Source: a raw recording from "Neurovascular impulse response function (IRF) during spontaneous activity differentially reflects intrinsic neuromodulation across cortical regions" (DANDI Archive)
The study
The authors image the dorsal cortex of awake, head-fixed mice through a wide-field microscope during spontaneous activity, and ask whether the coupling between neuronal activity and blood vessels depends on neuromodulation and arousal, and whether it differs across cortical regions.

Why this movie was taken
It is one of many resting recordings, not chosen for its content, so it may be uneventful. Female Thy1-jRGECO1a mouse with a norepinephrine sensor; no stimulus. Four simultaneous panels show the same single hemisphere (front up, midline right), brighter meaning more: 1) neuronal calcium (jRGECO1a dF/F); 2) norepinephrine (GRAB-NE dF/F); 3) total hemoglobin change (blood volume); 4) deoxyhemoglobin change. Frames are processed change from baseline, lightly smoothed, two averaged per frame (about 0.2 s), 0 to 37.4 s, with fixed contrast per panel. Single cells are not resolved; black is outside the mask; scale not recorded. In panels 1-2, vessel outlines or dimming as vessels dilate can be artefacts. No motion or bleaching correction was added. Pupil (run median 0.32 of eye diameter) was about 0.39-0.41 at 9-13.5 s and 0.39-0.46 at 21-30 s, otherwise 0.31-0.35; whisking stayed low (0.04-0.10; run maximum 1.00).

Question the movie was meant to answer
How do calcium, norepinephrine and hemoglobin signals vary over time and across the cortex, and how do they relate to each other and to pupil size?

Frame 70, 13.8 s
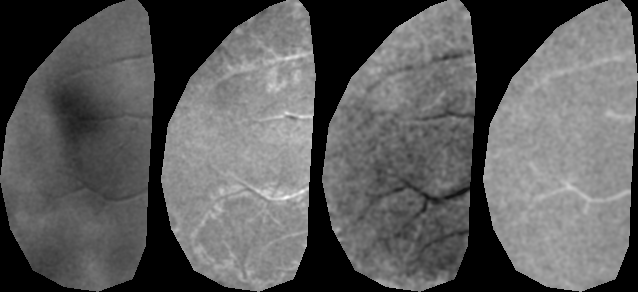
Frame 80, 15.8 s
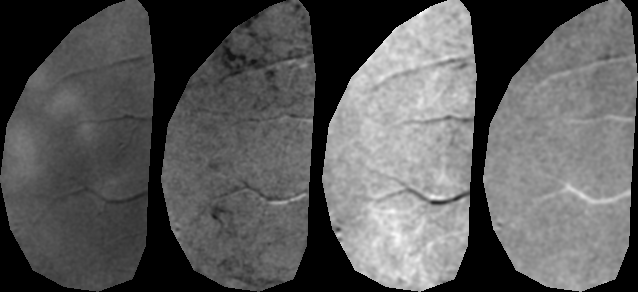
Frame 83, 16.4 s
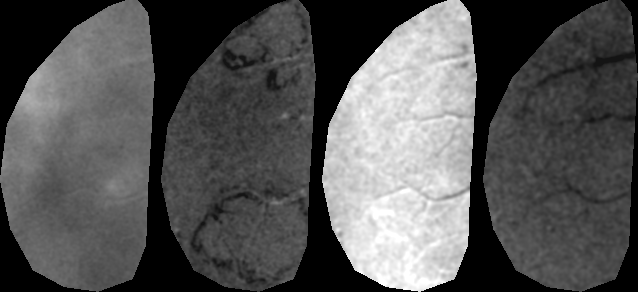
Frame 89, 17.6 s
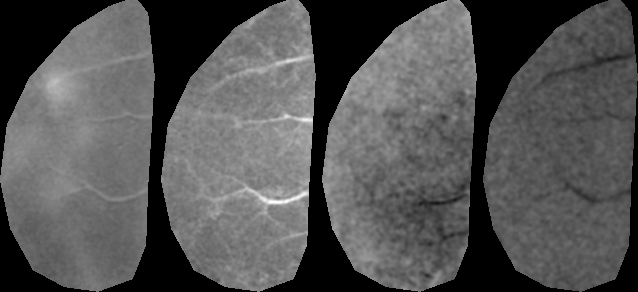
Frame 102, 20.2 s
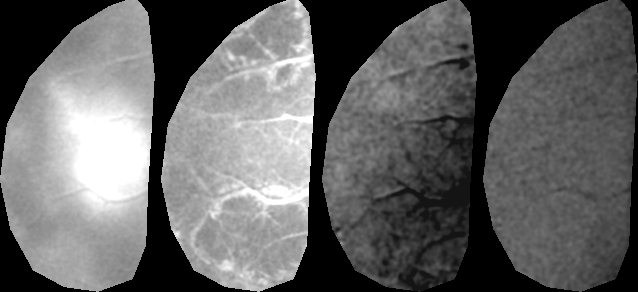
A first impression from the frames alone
Stereotyped exit from arousal: neuronal silence, oxygen depletion, then global refill. Seen: both dilations end with anterolateral calcium silence, a rise of deoxyhemoglobin in tissue and veins (peaks near 14.8 and 31.0-31.2 s), little total hemoglobin change during the main rise, then a hemisphere-wide refill 2-3 s after the pupil shrinks. Inference: flow may undershoot demand as arousal ends, and norepinephrine withdrawal may then release constriction. The fairly even deoxyhemoglobin rise also fits systemic desaturation, such as a breathing pause. The depletion is deeper after the longer arousal, but there are only two cases, and the refill at 34.4 s needs no deep depletion.

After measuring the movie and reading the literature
Brain oxygen dips as the pupil shrinks
In three recordings from two resting mice, all five clear pupil shrinkages came with a brief dip in cortical blood oxygen, but the rise in blood volume that followed is not special to them, and whether blood flow or breathing caused the dip was not measured.

The tests that would settle the cause, blood flow, respiration and arterial saturation, cannot be run on these movies. What follows is a timing result in three recordings from two mice.

Both arousal bouts in this movie end as the reader described. As the pupil narrows, calcium falls below baseline across most of the hemisphere, deepest anterolaterally, and deoxyhemoglobin climbs to +4.4 uM (15.0 s) and +5.3 uM (31.2 s) while total hemoglobin barely moves. About a second later total hemoglobin rises to about +1 uM.

Across the movies with usable pupil traces, 5 of 5 pupil falls carry a deoxyhemoglobin peak of at least 3.5 uM, and 5 of 6 peaks that large lie at such a fall. The association is suggestive rather than firm: 14-31% of equally long windows reach as high, the combined chance is about 0.09, and the pupil is coarsely binned. Only 5 of 11 peaks above 2 uM coincide with a fall.

'Stereotyped exit' claims too much. The refill follows 27 of 34 peaks that are not exits, and after the 6.6 s peak, with no dilation before it, it is larger than after either exit. Against moments matched for blood volume its size is no greater than expected (p 0.24), though modest rises are more frequent (p 0.009). Much of it is return from a low level. The event also begins before the pupil visibly shrinks, with calcium and oxygenation turning together near 11.4 and 27.3 s.

On mechanism, a calcium filter from the other movies predicts under half of each peak, but generalises poorly. The remainder could be a flow undershoot or a breathing change; breathing moves cortical oxygenation in awake mice (PMC6893036). An even deoxyhemoglobin map cannot choose, because ordinary hyperaemia in another mouse is just as even, and that mouse's exit includes a fall in volume.

The norepinephrine step is weakest. The sensor falls with the refill, not before it, and mirrors blood volume at or near zero lag on fast fluctuations, as uncorrected absorption would. The calcium dip is less exposed: vessel pixels imply about a quarter of its size, though coefficients vary with spatial scale.

Projection and excerpting: averaging two frames and smoothing cannot create a several-second change in opposite directions, and clipping only trims the second peak. Wide-field depth blur can make deoxyhemoglobin look more even than it is, two-wavelength conversion and fluorescence correction can cross-couple panels, and the clips were drawn from pupil-variable halves of runs.

The abstract reports failed calcium prediction at high arousal, not this event; the paper was not found. I judge it real, ordinary in kind, and new only in its alignment to pupil constriction.

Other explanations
1) Slower or paused breathing as arousal ends (systemic desaturation): about 30% as main driver; may coexist; untested. For: HbR rises in every pixel, HbO falls about one-for-one with HbT nearly flat; artery-like pixels rise as much as surroundings (5.34 vs 5.15; 6.99 vs 6.60); published respiration-driven oxygenation. Against or weak: HbR is equally even (CV 0.07) in a hyperaemic event with HbT +4 in movie 3998, and the 3998 exit has HbT -3.4 rather than flat; artery pixels include tissue light. A crude motion index showed nothing distinctive but was not validated for breathing.
2) Norepinephrine withdrawal releasing constriction (the reader's refill mechanism): about 10%. The sensor stays raised through most of the HbR rise and falls with the refill. It mirrors HbT at -0.2 to 0 s even on under-3-s fluctuations (main r -0.89 and -0.86; similar in four other movies, weaker in 3998), as residual absorption would; real inverse coupling is not excluded. In 022 NE is unchanged across three HbR rises (-0.30, +0.16, +0.08).
3) Calcium dip is residual HbR absorption: under 15% as full account. Vessel-pixel coefficient about -0.25% per uM gives about -1.3 of -5.5%, and the dip is focal. Against this dismissal: the whole-mask coefficient is -0.88, and fine-scale and vessel coefficients differ in sign (+0.24, -0.25).
4) Chance alignment of a common fluctuation with pupil falls: about 15%, see window test.
5) Display, splicing or averaging artefact: under 3%.
(Probabilities overlap, since the causes can coexist.)

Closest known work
Nearest: PMC6893036 (passages opened): awake head-fixed mice; cerebral oxygenation follows respiration rate at rest and in locomotion, in arteries too and without vasodilation. Same: global oxygenation change without volume change. Left as new: only the alignment of HbR peaks to pupil constriction at rest (5 of 5 falls).
PMC8282088 (passages opened): non-neuronal sources drive much spontaneous cortical oxygen fluctuation. Differs: no pupil-exit sequence in passages read.
PMC10592480 (passages opened): Thy1-jRGECO1a wide-field calcium, HbO/HbR and pupil; anterior lateral frontal activity varies with arousal after locomotion. Differs: correlation states on HbT; no HbR overshoot in passages read.
PMC11177117 (passages opened): closely matching four-colour imaging; 3-9% jRGECO1a crosstalk into the green channel and need for haemodynamic correction.
PMC11785022 (search abstract only): post-stimulus blood-volume undershoot depends on type-I nNOS neurons.

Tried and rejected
Refill specific to arousal exit: rejected (6.6 s event; 27 of 34 non-exit peaks; HbT-matched null for size p 0.24). Even HbR map as proof of desaturation: rejected, since hyperaemia is as even. Artery-versus-vein contrast: suggestive only. Motion index as breathing proxy: unvalidated. Depth against arousal length: too few events. HbR absorption as sole cause of calcium dip: rejected. Calcium alone as cause of HbR peak: underpredicts, but the filter is poor.

